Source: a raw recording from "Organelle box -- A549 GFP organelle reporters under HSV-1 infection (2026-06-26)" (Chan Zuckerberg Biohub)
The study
Live human lung adenocarcinoma cells (A549), each well carrying one GFP-tagged organelle marker, are left uninfected or given mCherry-tagged herpes simplex virus 1 (HSV-1) at MOI 3, and imaged by spinning-disk confocal.

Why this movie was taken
It is one of many fields collected for the archive, not chosen for what it shows. With this marker there are 32 infected fields (wells B3, C3) and 9 uninfected (A3). This field is infected. Top left: GFP-tagged SLC3A2, a plasma membrane marker, as a maximum projection that may not span the cells' whole depth. Top right: label-free phase, one plane. Bottom left: the virus's mCherry, which fills infected cells, one plane. Bottom right: Hoechst (DNA), one plane. There are only 7 frames, at 0, 3, 6, 9, 12, 15 and 18 h after virus was added, so cells can move, divide or detach unseen between frames. 0.352 µm per pixel. Fluorescence is shown at gamma 0.7 with fixed contrast; the brightest parts can saturate. Bleaching, drift and focus are uncorrected.

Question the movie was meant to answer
None is stated for this field; it can be asked whether, when and how the plasma membrane marker, cell shape, viral mCherry and DNA stain change over 18 h after virus is added, compared with uninfected fields.

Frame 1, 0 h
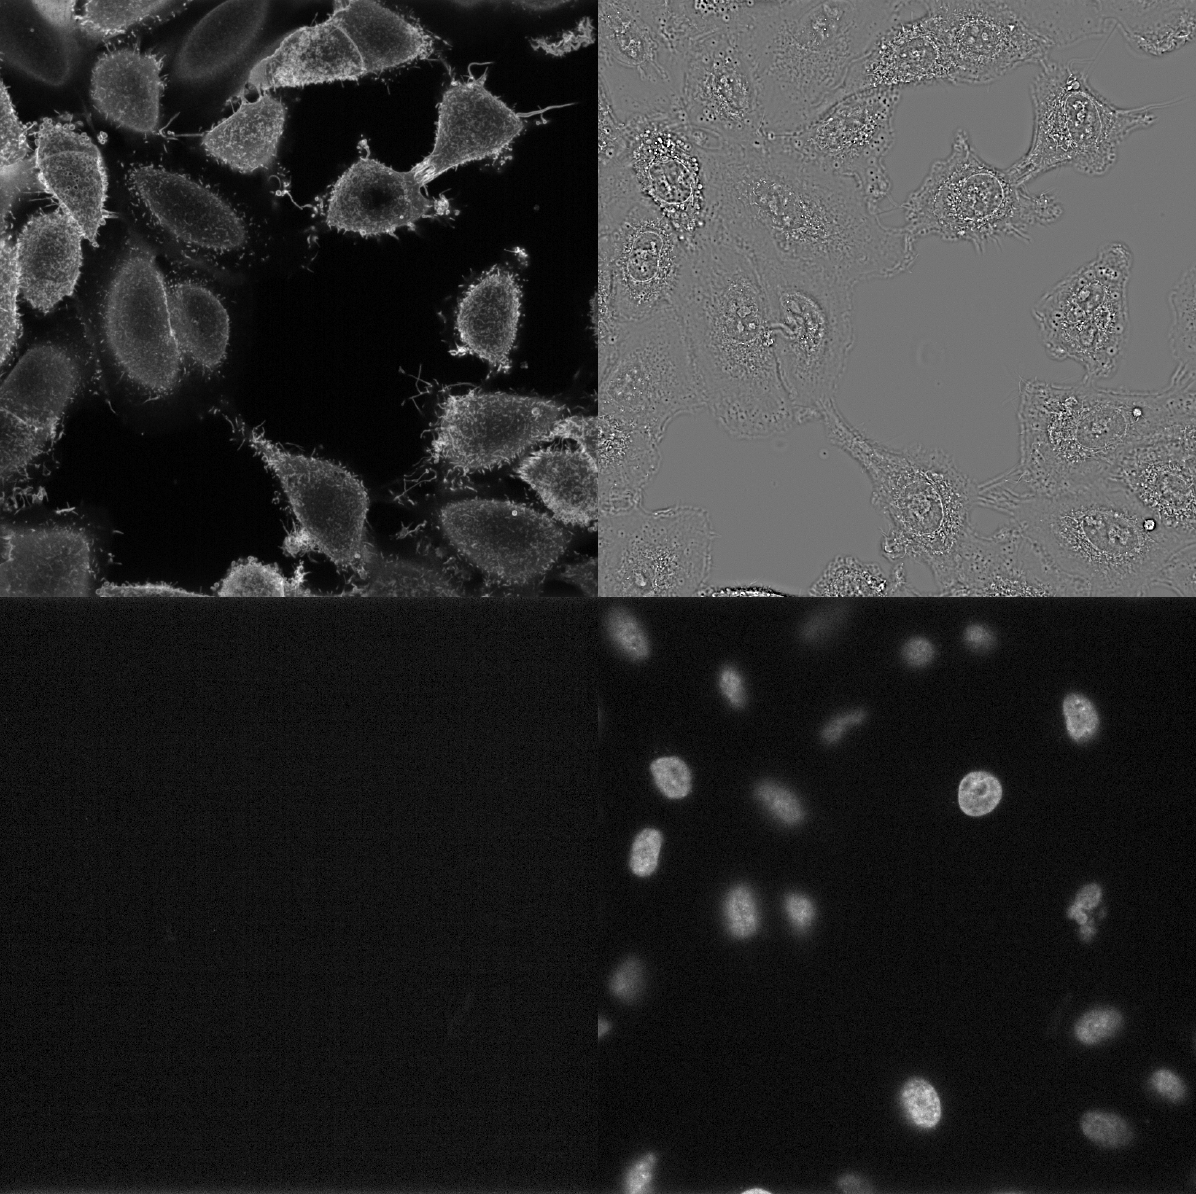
These A549 lung carcinoma cells form a loose, subconfluent epithelial layer, and their surface is reported by GFP-tagged SLC3A2 (CD98 heavy chain). In other work, this glycoprotein carries amino acid transporters such as LAT1 to the plasma membrane and supports integrin signalling, so it marks a surface used for both feeding and adhesion. HSV-1 normally fuses with the plasma membrane or an endosomal membrane, sends its capsid to the nucleus, and there transcribes and replicates its DNA. The experiment can test how that takeover alters the surface, cell shape and chromatin.

At 0 h the cells show no sign of viral gene expression: mCherry is at background, as expected before the virus has had time to make protein, so this says nothing about which cells have taken up particles. SLC3A2 outlines the cell bodies, brightens at several cell–cell contacts and extends into fine filopodia or retraction fibres at free edges. Phase shows most cells flat and attached, with broad, thin margins that carry little visible marker. Most nuclei are smooth ovals with mottled Hoechst staining. One isolated cell has a lobed, fragmented-looking nucleus yet remains spread; this is too early to blame on viral replication, and probably reflects an earlier mitotic error or damage.

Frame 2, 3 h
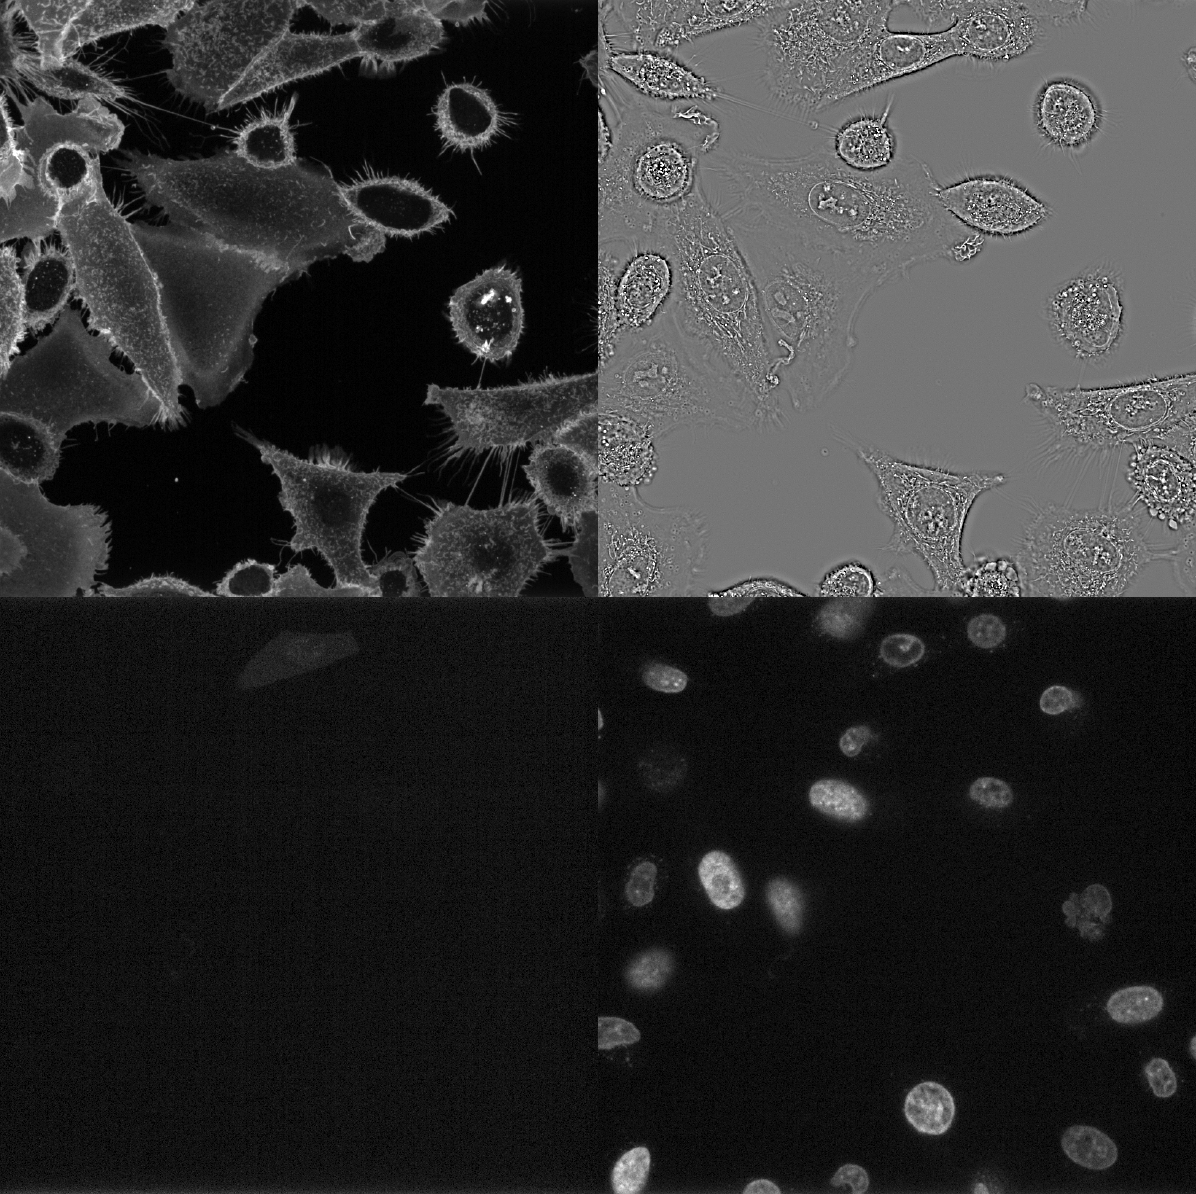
Viral gene expression has become detectable in one cell: faint mCherry fills an elongated cell in the upper cluster. Its nucleus shows Hoechst concentrated at the rim around a darker interior with a small central bright spot. That would fit early displacement of host chromatin by viral replication compartments; uninfected nuclei rarely look this rimmed, but some mCherry-negative nuclei here also do, so early undetected infection or the optics of thicker, contracted cells could contribute.

Several mCherry-negative cells have pulled in their margins and become round or spindle-shaped in phase, leaving SLC3A2-coated spikes, probably retraction fibres or filopodia. Their nuclei lack mitotic condensation. In the uninfected fields compared, almost every cell is still flat at this time and the obviously rounded ones are dividing, so infection below mCherry detection, or something else in the inoculum, is a better explanation than normal behaviour or imaging stress. Other cells stay widely spread.

SLC3A2 now covers thin lamellae and leaves rounded cells hollow, suggesting that the projection captures a lower slice. The marker-poor margins noted at 0 h were therefore probably missed. The cell with the lobed nucleus now shows bright SLC3A2 clusters inside its outline, possibly endocytosed or folded membrane.

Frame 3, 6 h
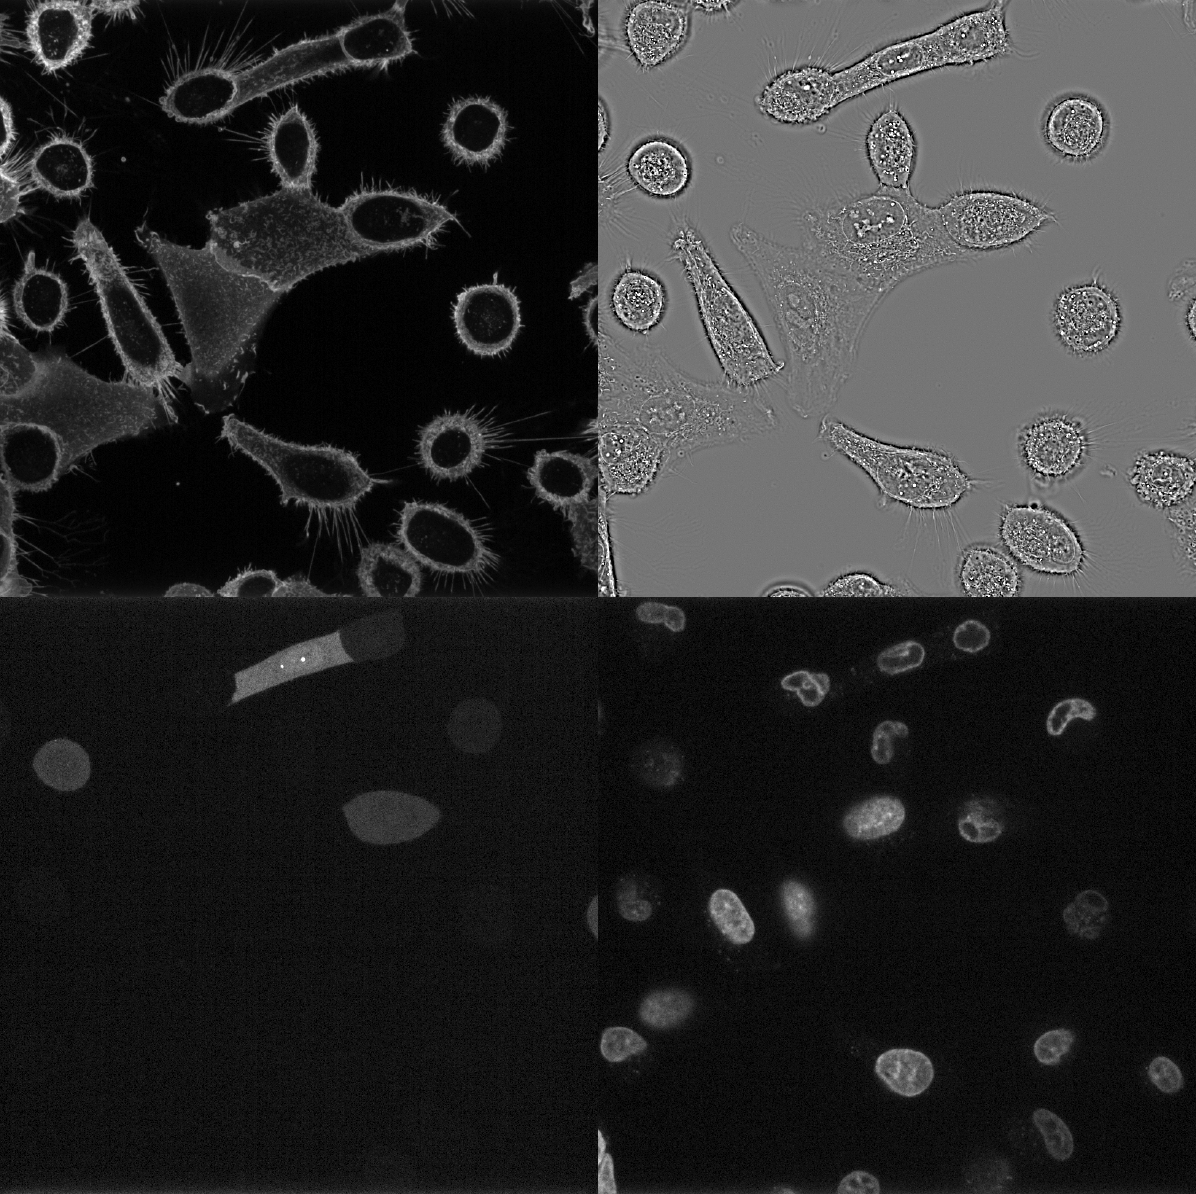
Infection is now spreading through its gene-expression program at different rates in different cells. The first mCherry-positive cell has brightened strongly and has two mCherry puncta over its nucleus, possibly concentrated viral or aggregated reporter protein. Its neighbour, a spindle cell and at least two round cells have become positive. The last three were already contracted but mCherry-negative at 3 h, which strengthens the idea that loss of spreading can precede detectable reporter, though some contracted cells remain negative.

Several positive cells have Hoechst confined to a thin rim, often around dark interior areas, and one nucleus is bent. About 8 of 19 measurable nuclei are now rimmed, against one at 3 h and none in uninfected fields at 6 h. That better supports viral replication compartments displacing host chromatin, as seen with labelled compartments in other cells [PMC6832731], although two negative cells look similar and may be at an earlier stage.

Most cells have retracted further, and the area covered by SLC3A2 falls by about 40%. The marker still coats cell edges and the fibres tethering them, so much of the change is membrane drawn in with the cell, but the signal over the remaining cell area is also about a fifth weaker. A few flat, mCherry-negative cells keep mottled nuclei. The lobed-nucleus cell has rounded, and its SLC3A2 clusters are no longer visible.

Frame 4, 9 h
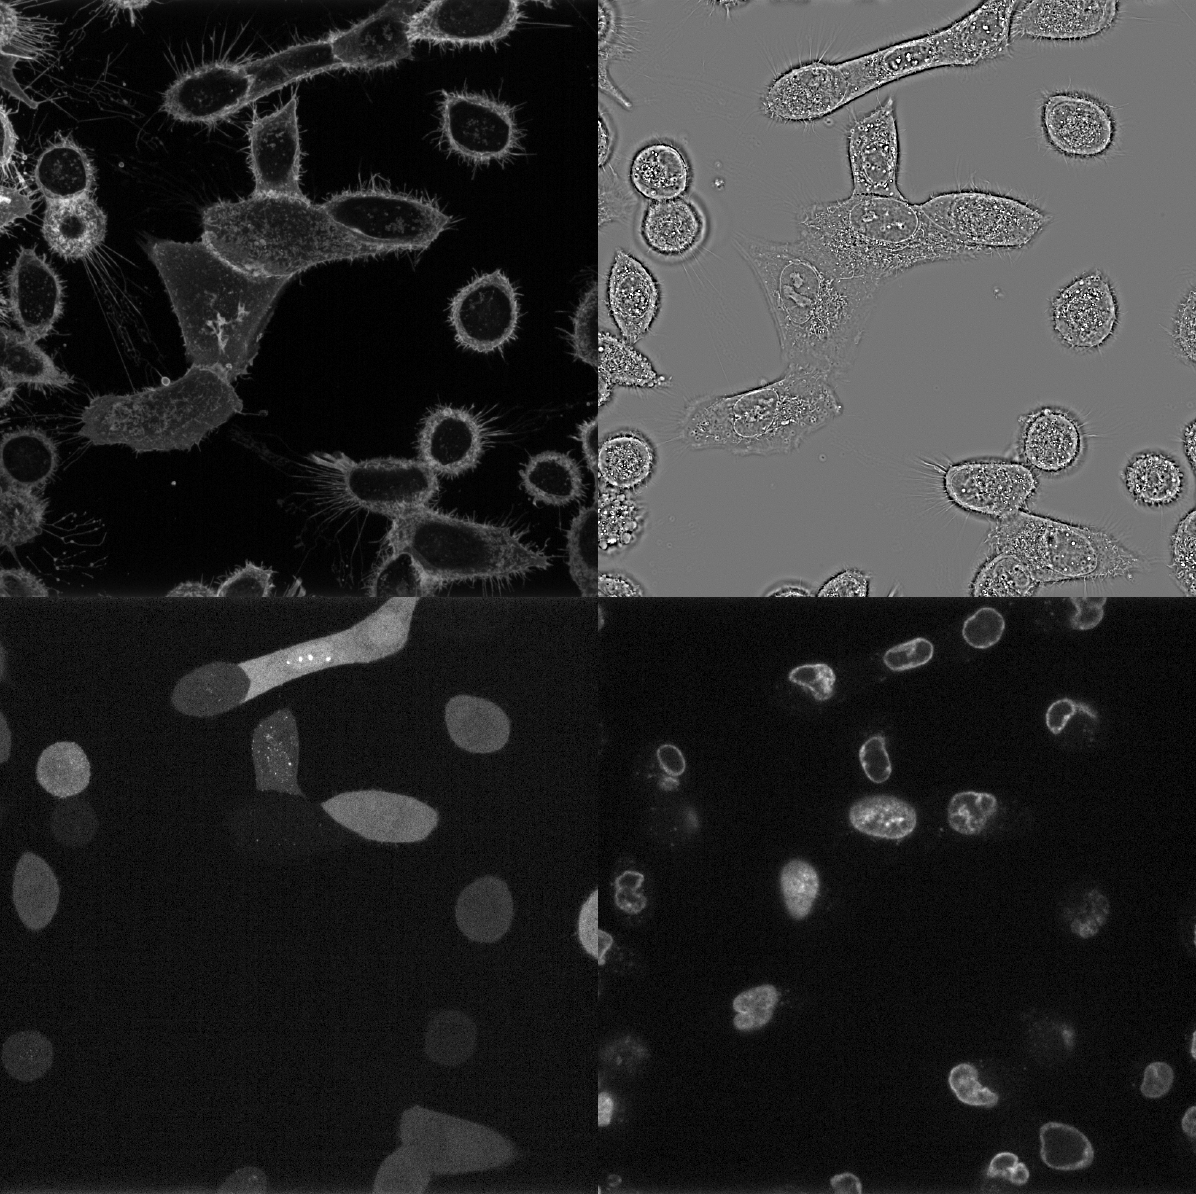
Viral gene expression has now spread to most cells, still at very different levels, probably reflecting uneven dose and start time. The first positive cell has four mCherry puncta over its nucleus, up from two. Its neighbour now matches its brightness, and the sharp mCherry step between them has gone; the neighbour may have caught up, or they may have fused, but an SLC3A2 boundary still seems visible. More positive nuclei are emptied ovals with Hoechst at the rim, strengthening the case for expanding replication compartments.

The spindle cell beside the flat cells has probably pulled back into the weakly positive round cell, which trails long SLC3A2-coated retraction fibres. Another contracted cell, with a bent nucleus, is still mCherry-negative. Contraction is not one-way: a positive cell nearby has spread again.

The flattest cell remains mCherry-negative with diffuse chromatin, yet gains branched SLC3A2 clusters near its nucleus, possibly membrane folds or internalised membrane, so these need not require detectable viral expression.

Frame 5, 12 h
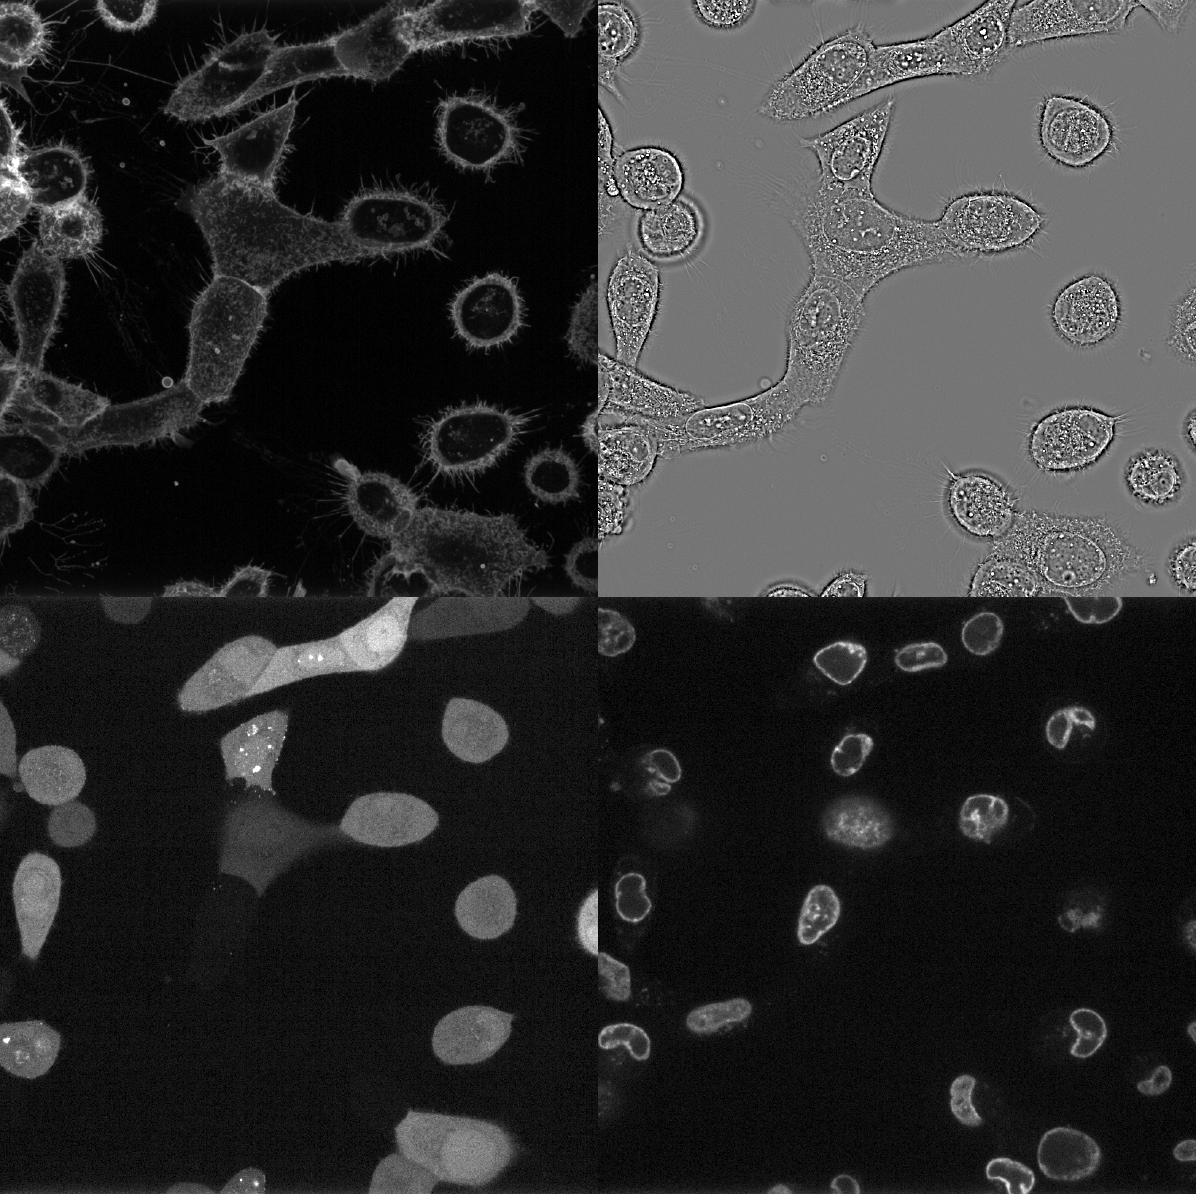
Viral gene expression now reaches some of the last flat holdouts. The broad central cell, barely above background at 9 h, fills with mCherry; the flattest cell below it turns faintly positive as it narrows, loses its SLC3A2 clusters and gains a rimmed, spotted nucleus. Brightness falls stepwise along this chain of touching cells, down to background in an elongated cell touching the flattest one, and mCherry specks lie at two of their contacts. That fits cell-to-cell spread, common for HSV-1, but delayed expression from the original inoculum could look the same.

Older infections have advanced: several nuclei are emptier inside their Hoechst rims, and a few also concentrate mCherry, suggesting viral protein or free reporter enters them. A clear mCherry border has returned between the first positive cell and its neighbour, making the fusion suggested at 9 h unlikely.

SLC3A2 still outlines every cell but is fading: the rims of cells that have stayed round are dimmer than at 9 h, including a small round cell still without mCherry, so the fading can precede detectable reporter. Host shutoff, which cuts host mRNA early in other cells [PMC7925104], or removal from the surface could contribute. Internal patches are clearer in rounded positive cells, perhaps endocytosed or folded membrane. The contracted cell with the bent nucleus is now barely above mCherry background, about as faint as the flattest cell.

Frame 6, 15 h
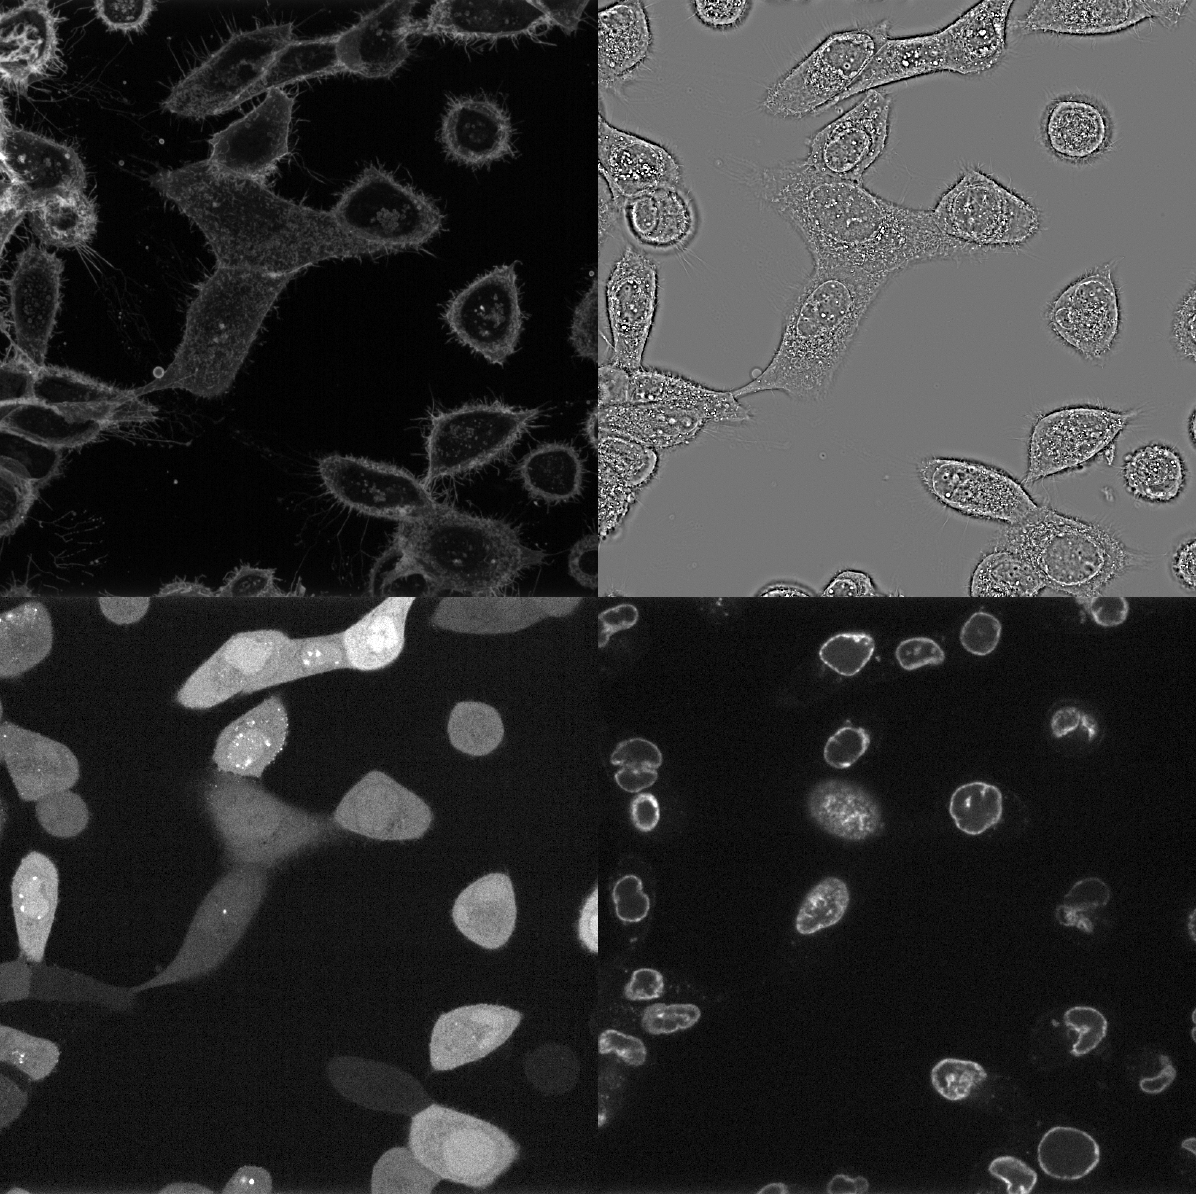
More of the late cells are now expressing viral genes, while older infections move deeper into their nuclear phase. The flattest cell has brightened clearly, and beyond it two touching cells have turned positive, the nearer one dimmer. The elongated cell that touched the flattest cell at 12 h, recognised by its nucleus, has pulled away and is still at mCherry background. Positivity therefore follows neither distance nor earlier contact along the chain; cell-to-cell spread and late starts from the inoculum both remain possible.

The contracted cell with the bent nucleus is now clearly though weakly mCherry-positive, as is a small round cell nearby, so contraction may precede detectable expression by many hours. That first cell has also elongated, and its nucleus has filled out.

More cells concentrate mCherry in their nuclei, and the nuclear signal that both neighbours of the first positive cell showed at 12 h is stronger. The nucleus of the cell attached to the broad central cell has cleared to a Hoechst rim, probably through replication-compartment growth. The broad cell itself keeps mottled chromatin despite rising mCherry, suggesting an earlier stage. SLC3A2 still outlines cells but continues to dim, even along rims of cells that stay round. The contact line between the broad and flattest cells is also fainter, perhaps reflecting loosening or a focus change.

